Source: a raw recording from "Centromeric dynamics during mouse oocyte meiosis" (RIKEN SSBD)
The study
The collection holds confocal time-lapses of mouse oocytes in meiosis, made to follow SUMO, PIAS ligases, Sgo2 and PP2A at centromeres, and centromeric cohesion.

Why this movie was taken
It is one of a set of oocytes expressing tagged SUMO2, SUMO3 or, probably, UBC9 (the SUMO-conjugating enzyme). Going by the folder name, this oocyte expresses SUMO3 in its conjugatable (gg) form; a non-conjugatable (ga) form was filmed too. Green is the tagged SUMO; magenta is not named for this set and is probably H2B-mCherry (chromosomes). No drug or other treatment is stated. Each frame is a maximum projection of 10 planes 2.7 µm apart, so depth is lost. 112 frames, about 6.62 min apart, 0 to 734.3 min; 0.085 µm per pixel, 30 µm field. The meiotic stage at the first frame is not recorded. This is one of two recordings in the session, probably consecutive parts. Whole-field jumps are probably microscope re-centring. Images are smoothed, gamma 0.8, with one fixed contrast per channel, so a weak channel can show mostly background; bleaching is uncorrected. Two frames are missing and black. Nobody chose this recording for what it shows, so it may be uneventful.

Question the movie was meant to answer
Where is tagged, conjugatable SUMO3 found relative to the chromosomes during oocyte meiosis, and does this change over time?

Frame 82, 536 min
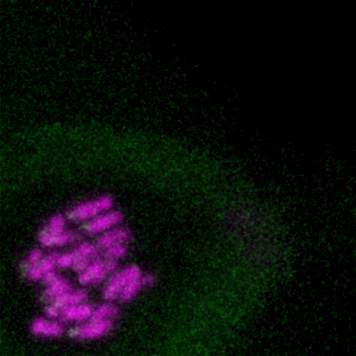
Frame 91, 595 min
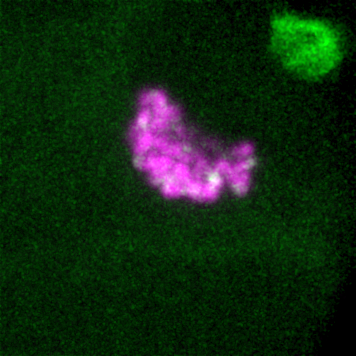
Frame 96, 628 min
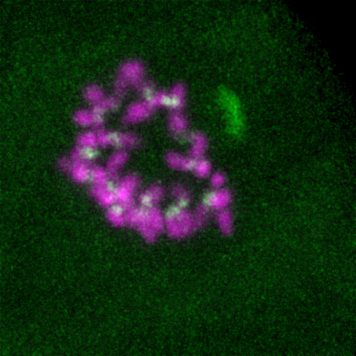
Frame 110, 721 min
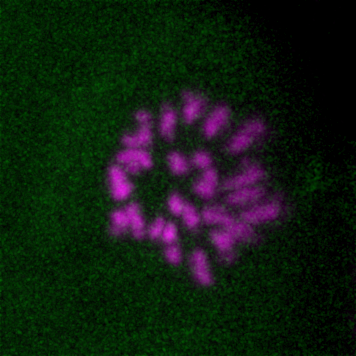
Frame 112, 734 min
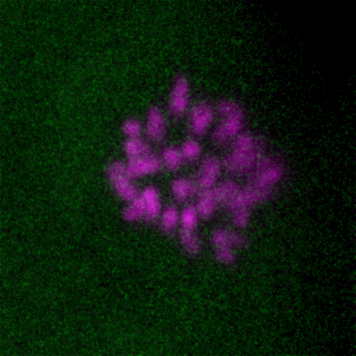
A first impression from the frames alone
A SUMO3-rich disc persists at the probable polar body neck for about 2.5 h after anaphase I. Seen: the brightest tagged-SUMO3 structure in the movie is not on chromosomes. It enters the view at 556 min, is a broad body about 7 by 5 µm without clear chromatin at 595-602 min, is a thin arc or plate at 615-628 min, and is a sharp bar of 6-7 µm against blurred chromatin at 668-688 min. It is still bright at 708 min. Established: a midzone/midbody forms between the two chromosome sets in anaphase I and telophase I. Inference: similar length in broad and thin views fits one disc seen face-on and then edge-on, probably a midbody or remnant that holds SUMO3 conjugates or binds SUMO3. My notes record a similar disc at the furrow of a second oocyte, whereas fixed oocytes reportedly lack endogenous SUMO-2/3 in the anaphase I midzone. It may therefore form only after anaphase, or depend on the tag.

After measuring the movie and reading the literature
SUMO-rich plate persists at the polar-body neck
In all three mouse eggs filmed through the first division here, tagged SUMO2 or SUMO3 built up in a plate at the neck of the forming polar body, and in the two filmed long enough the plate stayed bright for over two hours while SUMO on the egg's chromosomes faded.

When a mouse oocyte finishes meiosis I it pinches off a polar body, and a midbody forms in the neck (established). Is the bright SUMO3 body beside the dividing chromosomes that structure?

Two tests that would settle it cannot be run: no midbody marker was imaged, and no non-conjugatable, GFP or UBC9 oocyte here reaches anaphase. What follows concerns tagged, probably overexpressed SUMO in three oocytes.

The body is real. It first shows at the field edge at 556 min, about 20 min after the chromosome sets separate, is about 7 by 5 µm when fully in view, and later a bar against polar-body chromatin, seen until 714 min. It vanishes twice between 615 and 655 min, so continuity is inferred. Depth clipping in the projection could create those gaps and the apparent thinning, so the first reader's disc seen face-on and then edge-on is not supported. Projection could also stack a body above or below the neck onto it, but not in three oocytes alike, nor could it create a signal several times brighter than cytoplasm.

It repeats in 3 of 3 dividing oocytes. The SUMO2 oocyte is clear, at up to 19 times cytoplasm, with no detections before anaphase. The second SUMO3 oocyte is weaker: a furrow band recognised by position, where automatic detection is unspecific.

The best reading is the midbody or its remnant (about 90%, inferred from place and timing). The known oocyte midbody has a cap bulging towards the polar body. The body bulges away from the egg in 12 of 14 full-view frames here and 10 of 11 in the SUMO2 oocyte. Against a strict cap match, the published cap is gone by 2 h 20 min, whereas this body is still curved at about 165 min. I put cap substructure at 55%.

In 2 of 3 oocytes the neck signal outlasts the chromosomal one: in the main movie chromosomes fall from 4.7 to 1.4 times cytoplasm while the plate stays near seven. In the third, which ends 66 min after the sets separate, chromosomal signal rises instead; both others begin fading only after about 85 min, so it neither supports nor refutes this.

Nearest in print: SUMO at the somatic midbody is already stated, with a SUMO target acting in abscission. Fixed mouse oocytes reportedly show SUMO-2/3 only on chromosomes at anaphase I, but telophase was not listed; worm oocytes lose central-spindle SUMO by late anaphase. What remains new is the site in a live mouse oocyte and its persistence. The source paper could not be opened and may show it. Whether the SUMO is conjugated, endogenous or functional there is untested.

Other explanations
1. Aggregate or debris: about 4%. For: bright specks exist (main frames 1, 102-104; L17 frames 1-3, 103). Against: they are small and scattered; the plate is at the neck in 3 of 3 oocytes.
2. Real midbody, but tagged protein merely trapped or non-covalently bound: about 40%. For: no dividing ga or GFP control; tagged protein probably overexpressed; fixed oocytes show endogenous SUMO-2/3 only on chromosomes at anaphase I. Against: enrichment of 6-19x over cytoplasm.
3. Labelled midzone microtubule bundles rather than a shell: undecided. Stripes in SUMO2 frames 79-91 are 1-3 µm apart and could be fibres, or 2.7 µm optical sections of a dome collapsed into one image.
4. Chromatin or bleed-through from red: about 1% for the main movie (red/green slope 0.02 without overlap). In the SUMO2 movie the slope is 0.25-0.46, probably green leaking into red, but H2B in the midbody is not excluded there.

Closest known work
Nearest: PMC7390632 (opened). It states from earlier work that SUMO accumulates at the midbody during cytokinesis, and shows KIF4A SUMOylation promoting abscission in human cells. Same modifier and site; left as new: a mouse oocyte, live, with hours-long persistence.
PMC10654508 (opened): mouse oocyte midbody and cap filmed with MKLP1-GFP. Same place and broad timing; no SUMO in the passages returned.
PMC11496499 (opened): endogenous SUMO-2/3 only on chromosomes at anaphase I in fixed mouse oocytes, Aurora B in the midzone. Apparently contrary; its listed stages omit telophase.
PMC6679583 (opened): GFP-SUMO in the C. elegans anaphase I central spindle, peaking early and lost by late anaphase. Similar place, opposite persistence.
PMC4616058 (opened): the SUMO protease SENP3 between separating chromosomes in mouse oocytes; enzyme, not SUMO.

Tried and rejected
Flat disc turning edge-on: not supported; summed signal collapses as if clipped in depth. Stripes as filaments: undecided. Non-conjugatable control: ga movie never divides. Automatic detection in L17: not specific, about 45 earlier hits on cytoplasm. Chromosomal fading in L17: not seen, signal rises. Growth in the main movie: confounded by saturation and depth; in SUMO2 the ratio rises 9.6x to 14.9x at 509-523 min, fully in view and before saturation, though depth shift is not excluded. Bleaching as cause of chromosomal fading: unlikely alone, since the values are ratios to cytoplasm, but spreading and focus may contribute.

